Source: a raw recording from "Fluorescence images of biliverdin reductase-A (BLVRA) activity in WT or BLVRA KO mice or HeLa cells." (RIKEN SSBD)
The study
NIR-GECO1, a near-infrared calcium indicator, needs biliverdin as its chromophore; biliverdin reductase-A converts biliverdin to bilirubin. Wild-type and Blvra-/- cells were imaged before and after 1 µM ionomycin, a calcium ionophore, in two independent experiments.

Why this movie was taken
It is one of several wild-type controls for the knockout recordings. SV40 large T-immortalised wild-type mouse embryonic fibroblasts express NIR-GECO1-P2A-EGFP. Left, grey: NIR-GECO1 (635 nm), an inverse indicator that dims when calcium rises; weak signal may include autofluorescence. Right, green, same field: free EGFP (488 nm), an expression reference, not a calcium sensor. Confocal, one plane, 20x, 1.242 µm/pixel; 40 unevenly spaced frames, 0 to 1027 s. Ionomycin is inferred, not labelled: the archive calls this file only "before addition". Addition is placed between the third and fourth frames (42-62 s), where the raw field jumped 21 µm; this was removed by translation and cropping. Focus probably shifted there too, which would affect both panels. Lightly smoothed, fixed contrast per channel, gamma 0.7, no bleach correction; brightness cannot be compared between panels or movies.

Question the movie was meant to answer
Does the NIR-GECO1 signal in wild-type fibroblasts change after ionomycin, relative to EGFP, and if so when and in which cells?

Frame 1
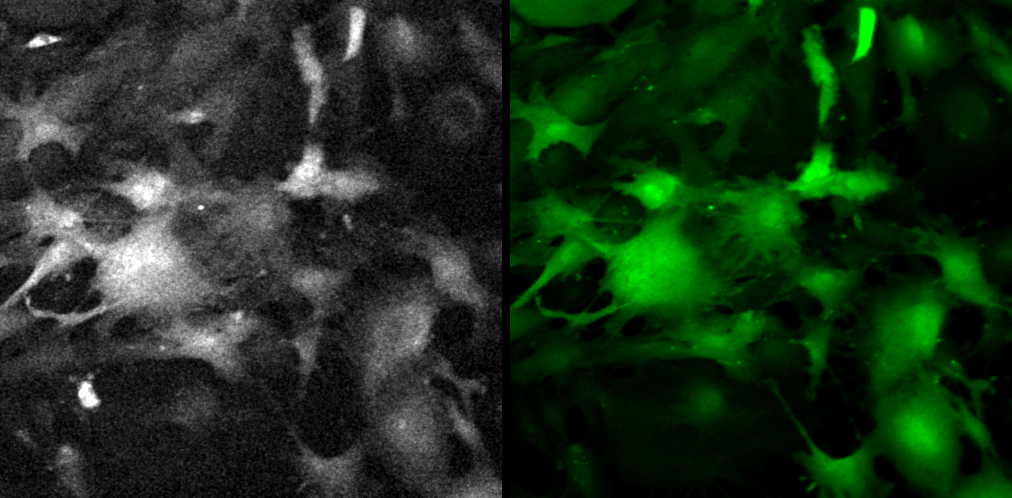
These wild-type fibroblasts make NIR-GECO1 and EGFP from one transcript, split at the P2A site, so EGFP reports how much construct each cell expresses. NIR-GECO1 fluoresces only after it binds biliverdin, which heme oxygenase makes from heme and BLVRA reduces to bilirubin. With BLVRA intact, probably only part of the sensor carries chromophore, so its brightness depends on expression, biliverdin supply and calcium together. Resting fibroblasts normally hold cytosolic calcium near 100 nM by pumping it out and into the ER. Ionomycin should overwhelm those pumps, carrying calcium in and emptying stores, and the sensor should dim while EGFP holds steady.

Before the inferred addition, the cells look attached and healthy: they are spread, overlapping and joined by long processes. The large cell left of centre and its neighbours carry clear NIR-GECO1 signal, as expected of chromophore-loaded sensor at low calcium, although one frame cannot establish resting calcium. The two big cells at lower right match that cell in EGFP yet show weaker NIR-GECO1, perhaps from less biliverdin, higher calcium or a different depth. The compact near-infrared body below the large cell has no EGFP counterpart, so it is probably autofluorescent debris and should not be scored as a responder.

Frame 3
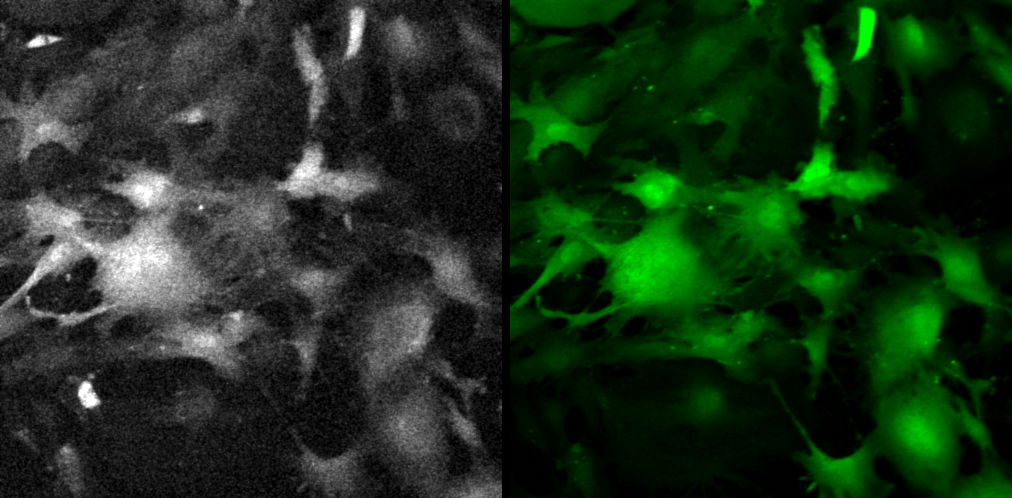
The fibroblasts are still at rest. This third frame was recorded at 42 s (the label assumes even spacing), so it is the last one before the inferred ionomycin addition, and it completes the baseline. NIR-GECO1 stays bright in the large cell and its neighbours and changes by only about 2% there, while EGFP, spread shapes and processes also hold steady. No cell therefore shows a calcium rise large and long enough to register, though sampling this sparse could miss brief transients.

The two big lower-right cells remain weaker in NIR-GECO1 than their EGFP would predict. That persistence argues against a passing calcium spike and fits a stable difference, probably in biliverdin loading or depth, although sustained higher calcium is not excluded. The steady signal also suggests that chromophore-bound sensor is neither bleaching nor accumulating noticeably so far, but three frames cannot rule out slow drift.

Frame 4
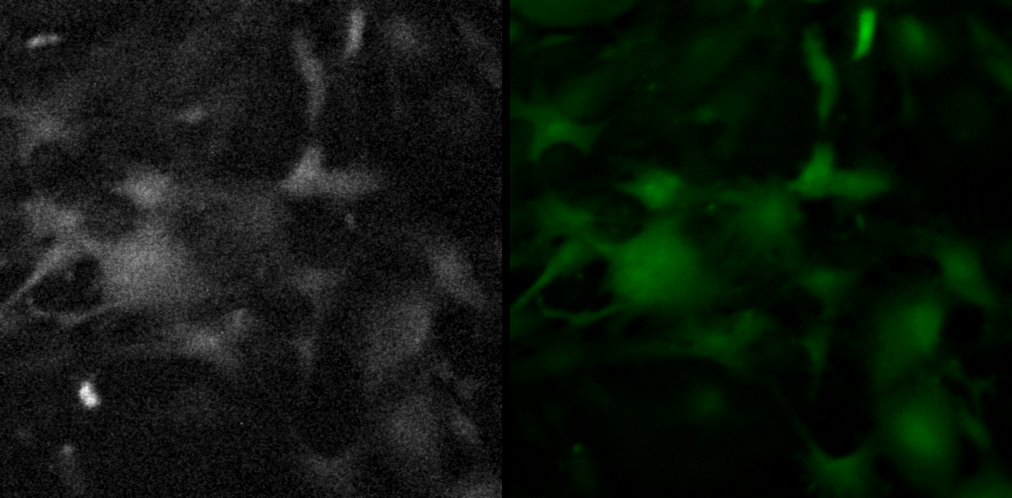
The fibroblasts have probably just met ionomycin, because this is the first frame after the inferred addition (recorded at 62 s), but their sensor has not yet responded. The ionophore can raise cytosolic calcium within seconds, which would quench NIR-GECO1 and leave EGFP alone. Instead both proteins fall together, to roughly 30% of baseline in every cell measured, thick or thin. The ratio of NIR-GECO1 to EGFP stays at or slightly above its resting value in the large cell, its neighbours and the lower-right pair.

A shared loss of this size is most simply optical. Fine processes and small puncta blur in both channels and the presumed debris dims and blurs too, so a focus shift probably explains much of it. Leakage of both proteins is unlikely, because cell bodies keep their outlines without rounding or collapse.

The unchanged ratio leaves little room for a hidden calcium response, and none that is already complete. In two sister wild-type recordings the ratio fell to about 0.3 of baseline at the equivalent frame, so a prompt rise would have shown. Either calcium has not yet risen much here, or ionomycin is still mixing in.

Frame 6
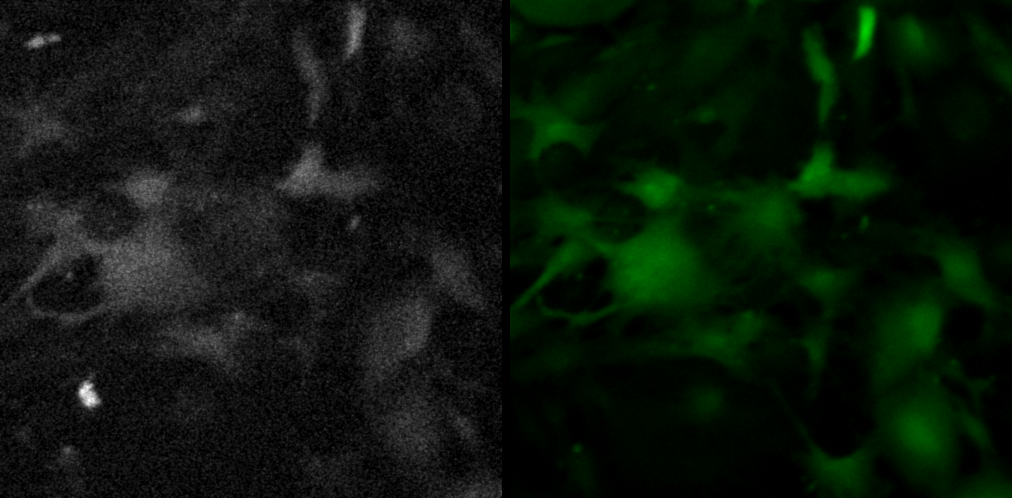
The fibroblasts now show the first sensor-specific sign of a calcium rise, and it is widespread. NIR-GECO1 holds relative to EGFP through 82 s (frame 5), then falls by 110 s (recorded time of this frame). Its ratio to EGFP drops by about a third in the large cell, somewhat more in its left-hand neighbours, and clearly in the spread cell above them, the rounded cell and the elongated cell, while EGFP rises slightly. Ionomycin has probably carried calcium in and released ER stores faster than the pumps can clear it, so calcium-bound sensor loses fluorescence while the protein stays in place.

Bleaching fits poorly with a plateau followed by a step, and weaker 635 nm excitation should also have dimmed the presumed debris, which stays bright. Small puncta sharpen, however, so a slight refocus may contribute to the EGFP gain. The T-shaped cell's body and the lower-right pair fall least, the upper of that pair hardly at all, so cells differ in how fast they load calcium.

The delay after the inferred addition could reflect slow mixing, or addition later than assumed. Cell outlines and processes persist, so the cells are not visibly contracting or lysing.

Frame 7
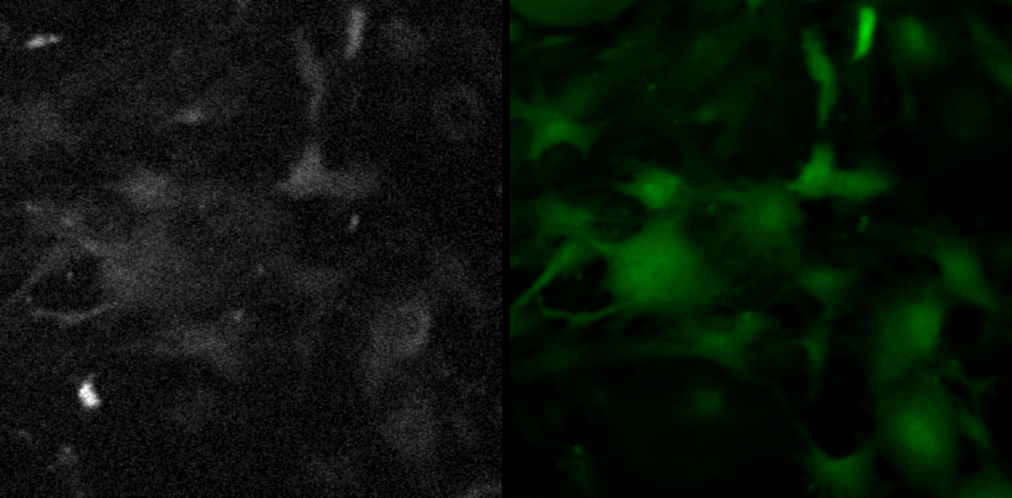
The fibroblasts' calcium rise is probably deepening, because NIR-GECO1 dims further by 142 s (recorded) while EGFP stays almost unchanged. In the large cell the ratio of sensor to EGFP is now about a third of its resting value, half the level of one frame earlier. Its left-hand neighbours are similar, and the rounded cell and the spread cell at the far left reach just over 40%. This argues against a brief spike that the pumps quickly reversed, and fits ionomycin still carrying calcium in faster than it is cleared.

The upper lower-right cell now dims clearly, so it was late rather than unresponsive, and its neighbour just above falls to about 30%. A faint rim, probably around the nucleus, stands out in the upper lower-right cell as its centre dims. The cell at upper right has shown a similar rim since the start. Its rim keeps its signal while its centre fades, which fits unquenched perinuclear autofluorescence better than a new calcium pattern, although less quenched sensor there is possible. EGFP shows no such rims.

The T-shaped cell's body dims less, so responses differ between cells. The presumed debris stays bright, which again argues against weaker excitation, and outlines persist without visible lysis.

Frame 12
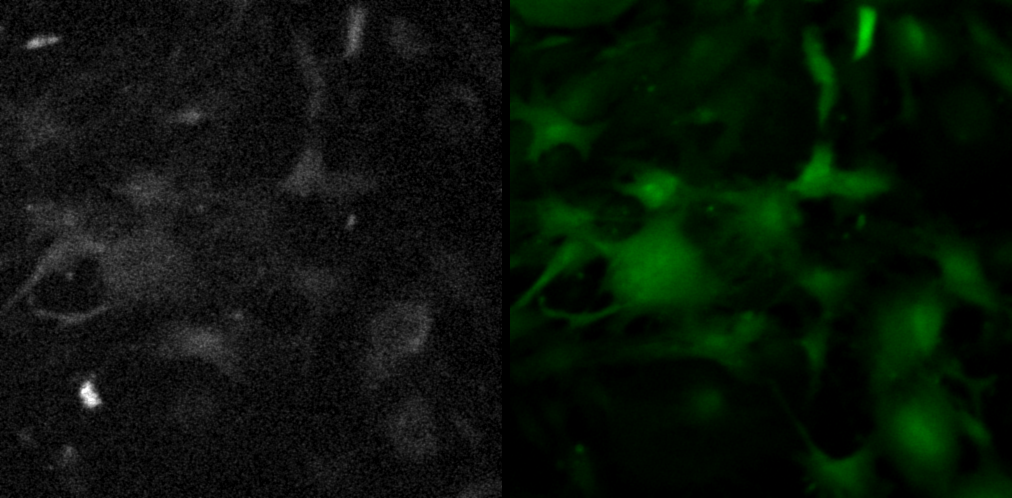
The fibroblasts have mostly moved from a deepening calcium rise to a sustained one. NIR-GECO1 in the large cell levels off at about 30% of its resting ratio to EGFP, and stays there for two minutes to 267 s (recorded), while EGFP stays steady. This suggests that ionomycin-driven entry and extrusion are now nearly balanced at high calcium, although the sensor may simply be close to its dimmest state.

The T-shaped cell and the elongated cell above it are still catching up. Sensor fades gradually in the T-shaped cell's body (from about 60% to 40%) and right arm (50% to 31%), without matching EGFP loss. They probably load calcium more slowly, though bleaching could contribute.

Two cells go the other way. In the cell below the large one a central patch of NIR-GECO1 brightens modestly from about 190 s and persists, and the elongated neighbour to the left of the large cell also regains some sensor signal relative to EGFP. Plasma-membrane pumps may be lowering calcium locally, but a small depth or shape change is possible. The perinuclear rims persist, and no cell visibly retracts or lyses.

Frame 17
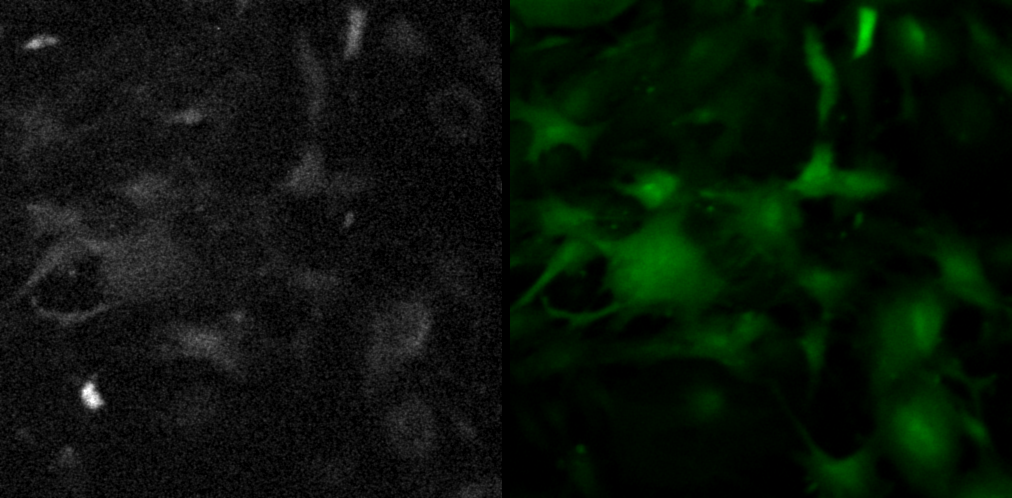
The fibroblasts are now holding a sustained calcium rise rather than recovering. NIR-GECO1 in the large cell and its left-hand neighbours stays near its low level for another two minutes, with only frame-to-frame flicker, while EGFP is nearly unchanged. Pumps have therefore not visibly restored resting calcium, probably because ionomycin keeps letting it back in. A sensor already near its dimmest state could, however, hide further rises or modest falls.

The T-shaped cell completes its late response. Its right arm fades only a little further, bottoming at about a quarter of its resting ratio by roughly 320 s, and then holds above background to 391 s (recorded) while its EGFP persists. A fall that stops fits calcium loading reaching its plateau better than continuous bleaching, and the still-bright patch in the cell below the large one also argues against strong bleaching everywhere. That patch holds rather than growing, so it does not show a progressive recovery.

The curved process beside the large cell keeps its place and stays intact, while the nearby debris creeps about 2 µm. No cell visibly rounds up or lyses.

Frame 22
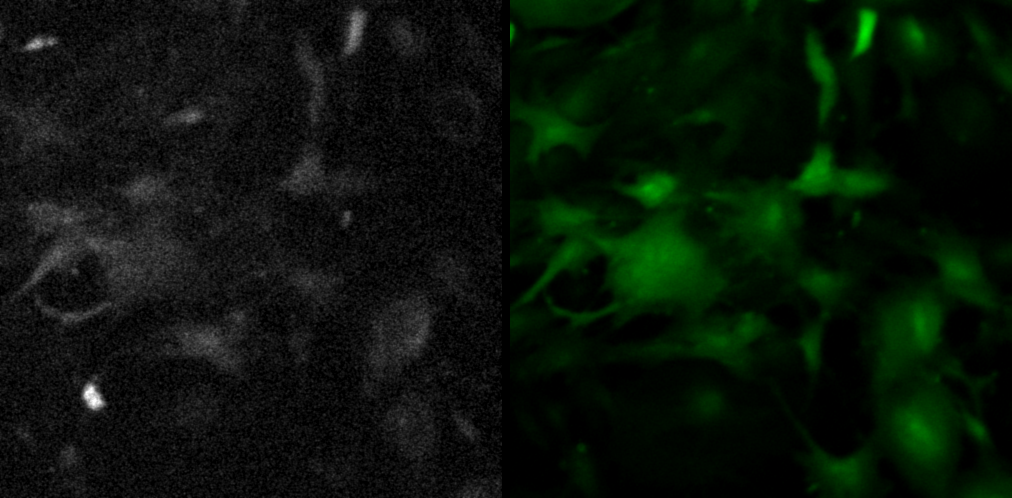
The fibroblasts begin to diverge: most stay in the high-calcium state, but a few start to regain sensor signal. In the large cell's two left-hand neighbours and in the elongated cell above the T-shaped one, NIR-GECO1 climbs slightly faster than EGFP between 391 and 516 s (recorded), reaching roughly 40 to 55% of the resting ratio. Their pumps may be starting to win against ionomycin-driven entry. The gain is small, and a change in depth or thickness could contribute, although that should lift both proteins alike.

The large cell stays at about 30% of its resting ratio, and the T-shaped cell's body and right arm stay low but above background, all keeping their EGFP. Entry probably still matches extrusion there, and a nearly quenched sensor would reveal little change.

The patch in the cell below the large one holds steady. In the upper lower-right cell, sensor and EGFP shift together over the nucleus, so its changing rim is not evidence of recovery. Processes and EGFP-filled bodies persist, so nearly eight minutes of probable ionomycin exposure has caused no visible lysis.

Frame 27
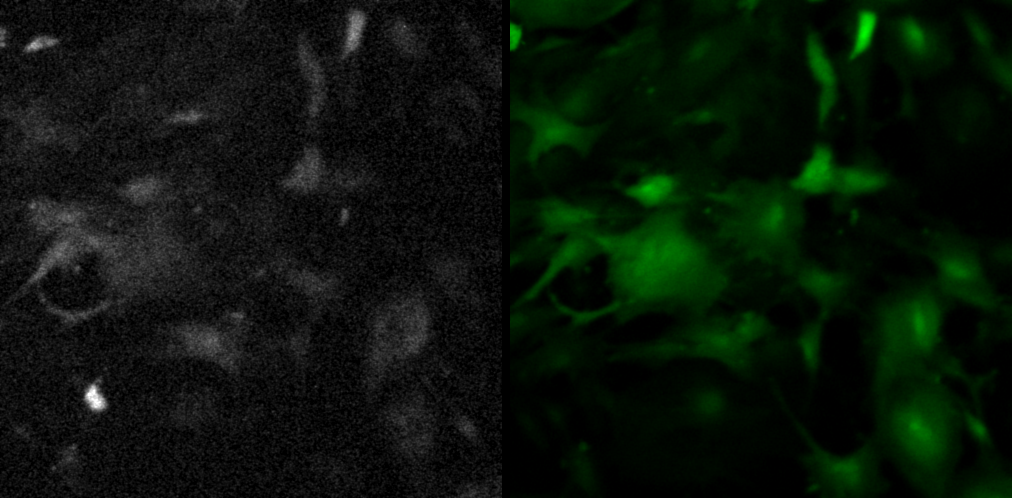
The fibroblasts now split more clearly into cells that recover some sensor signal and cells that do not. In the large cell's left-hand neighbours and the elongated cell above the T-shaped one, NIR-GECO1 keeps rising relative to EGFP, to about 45 to 60% of the resting ratio by 654 s (recorded). Falling calcium is the likely reason, with plasma-membrane pumps probably outpacing the ionophore in those cells. The large cell and the T-shaped cell's right arm stay below about 30%, so entry probably still matches extrusion there, or their sensor is too nearly quenched to report a modest fall.

The rounded cell above the large one is different: it becomes more compact and its NIR-GECO1 and EGFP rise together, so shape or depth explains its brightening. The texture of the large cell sharpens as well.

In the upper lower-right cell the dark centre and rim remain visible where EGFP is bright. The cell probably has less sensor in its nucleus than around it: small EGFP enters nuclei freely, whereas proteins above an often-cited 40 to 60 kDa pass the pores poorly (PMC9437005). Processes and EGFP-filled bodies persist without visible lysis.

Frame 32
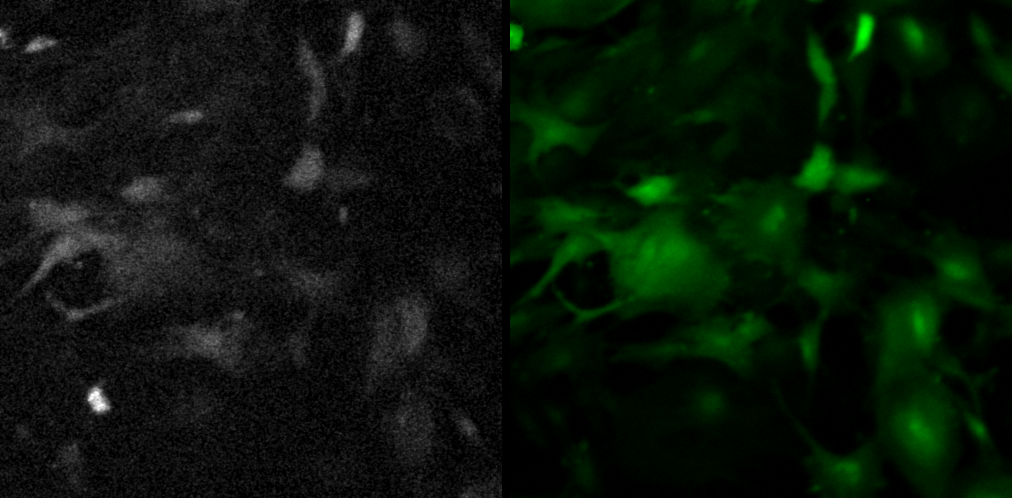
The fibroblasts' partial recovery spreads, though not to every cell. By 799 s (recorded), 12 to 13 minutes after the inferred ionomycin addition, the large cell's left-hand neighbours and the elongated cell above the T-shaped one have regained about 55 to 67% of their resting sensor-to-EGFP ratio. The T-shaped cell's body now joins them, climbing from about 40% to 53%. Pumps are probably lowering calcium in these cells despite the ionophore. The large cell stays near 30% and the right arm changes little, so they probably remain at high calcium.

Shape changes too. The T-shaped cell's body becomes rounder and smoother, with a smaller footprint, and its link to the right arm looks thinner. Compaction concentrates both proteins, but NIR-GECO1 rises much more than EGFP there, so it cannot explain the whole gain. The curved process beside the large cell is drawn from an arc into an angle at its lower bend. Sustained calcium can drive actomyosin contraction through myosin light-chain kinase, so mild retraction is plausible, though the nearby debris moves the same way, as if the cells pull on shared matrix.

The patch in the cell below the large one holds. EGFP stays inside the cell bodies, so there is no visible lysis.

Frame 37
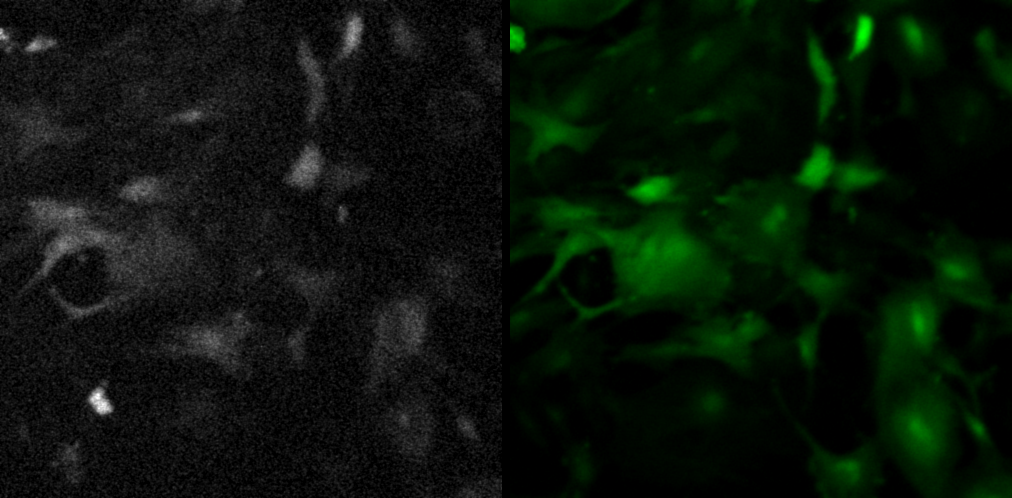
The fibroblasts keep diverging. Nearly 15 minutes after the inferred addition, NIR-GECO1 in the large cell's upper left-hand neighbour and in the T-shaped cell's body still rises relative to EGFP, to roughly 62 to 65% of the resting ratio by 944 s (recorded), and the elongated cell above reaches a similar level. The elongated left neighbour has levelled off there. Pumps are therefore probably restoring part of the calcium balance in these cells, or ionomycin's effect on them is waning. The large cell remains near a third of its resting ratio while its EGFP holds, so it shows no comparable recovery.

Slow retraction continues. The T-shaped cell's body becomes still more compact, gaps between neighbouring cells widen, and the curved process beside the large cell stays pulled into an angle around the cell-free gap, in both channels. Calcium-driven actomyosin tension could do this. The nearby debris shifts the same way by about 4 µm while other parts of the field hardly move, so the cells may be pulling on shared matrix rather than the whole field drifting. The process stays continuous and EGFP stays inside the cells, so they show mild remodelling without visible lysis.

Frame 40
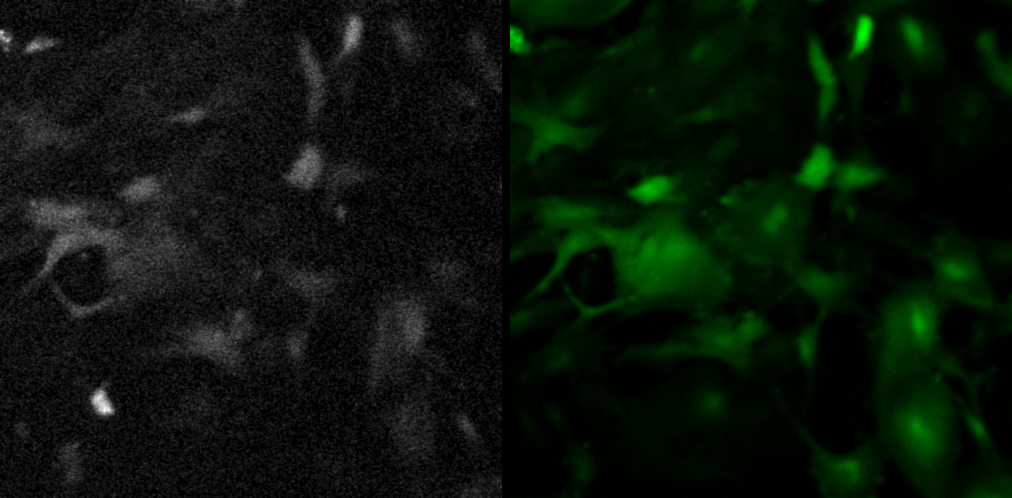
The fibroblasts end the recording in two states, about 16 minutes after the inferred addition. The large cell and the T-shaped cell's right arm remain at about a third of their resting ratio of NIR-GECO1 to EGFP, so calcium probably stays high there. The large cell's left-hand neighbours, the T-shaped cell's body and the elongated cell above it hold at roughly 60 to 70%, with little change in the last frames. That incomplete plateau fits pumps and ionophore settling at an intermediate calcium level, though compaction, autofluorescence or newly loaded biliverdin could lift the signal too.

The process beside the large cell remains angular at its lower bend. It is probably under tension between its attachments, but it stays continuous, and EGFP-filled bodies show no visible lysis.

Overall, these wild-type cells show a sensor-specific loss beginning by 110 s, deepest by 142 s in the large cell and up to about 320 s in the T-shaped cell, followed by partial recovery in some cells. That fits a calcium rise whose duration varies from cell to cell. Because the sensor signal partly returns, bleaching cannot be the main cause of the loss, but the unlabelled addition limits how firmly ionomycin can be credited.

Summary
These fibroblasts make NIR-GECO1 and EGFP from one transcript. NIR-GECO1 fluoresces only with biliverdin bound and dims as calcium rises, while EGFP tracks expression and, partly, depth. Times here are recorded times. Through 42 s the sensor was steady, fitting resting cells. At 62 s both proteins fell to about 30% and fine processes blurred, but their ratio did not fall, so this step is probably optical. By 110 s NIR-GECO1 fell relative to EGFP in nearly every cell, and by 142 s the large cell reached about a third of its resting ratio. Ionomycin was probably carrying calcium in and emptying stores faster than pumps could clear it. The T-shaped cell lagged; its arm bottomed near 320 s. From about 400 s some cells partly recovered: the large cell's left-hand neighbours, the elongated cell and later the T-shaped body rose to about 60 to 70%. The large cell did not. Some cells compacted and gaps widened, without visible lysis.

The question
Yes, with limits. NIR-GECO1 falls relative to EGFP after the inferred addition, first at 110 s, not at the shared step at 62 s. Nearly all cells respond, with the T-shaped body and the lower-right pair slowest or weakest. The loss lasts to 1027 s in the large cell and the T-shaped cell's arm, but partly reverses in the cells named above. Bright debris argues against weaker excitation, and the recovery argues against bleaching as the main cause. In two sister wild-type recordings the ratio fell at the first frame after the jump, and in a sister knockout recording it fell within two to three frames and then partly recovered. Without a marked addition or vehicle control, ionomycin is the likely cause, not a proven one.

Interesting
1. Recovery differs between touching cells. Pump capacity, calcium entry or ionophore uptake may differ: in HEK293 cells, plasma-membrane calcium pumps can keep bulk calcium low despite continuing channel entry (PMC11234650). Compaction, autofluorescence or new biliverdin binding could contribute. Moderate confidence in the difference, low in its cause. Test: a second calcium indicator, pump block and a calcium-free chase.

2. In the upper lower-right cell the sensor is sparse, relative to EGFP, over the probable nucleus. This deficit is present at rest and the centre then dims more than the rim. Partial nuclear exclusion plus perinuclear autofluorescence could explain both; a cell at upper right shows such a rim from the start. Low to moderate confidence. Test: z-stacks, a nuclear marker and sensor-free cells.

3. The T-shaped cell's arm dims further than its body and does not recover with it. These may be two touching cells, as their near-separation by 1027 s suggests. The body rounds and the process beside the large cell is pulled into an angle from about 750 s; sustained calcium may drive actomyosin contraction, but ordinary motility could contribute. Low to moderate confidence. Test: a membrane marker, and blebbistatin with vehicle controls.

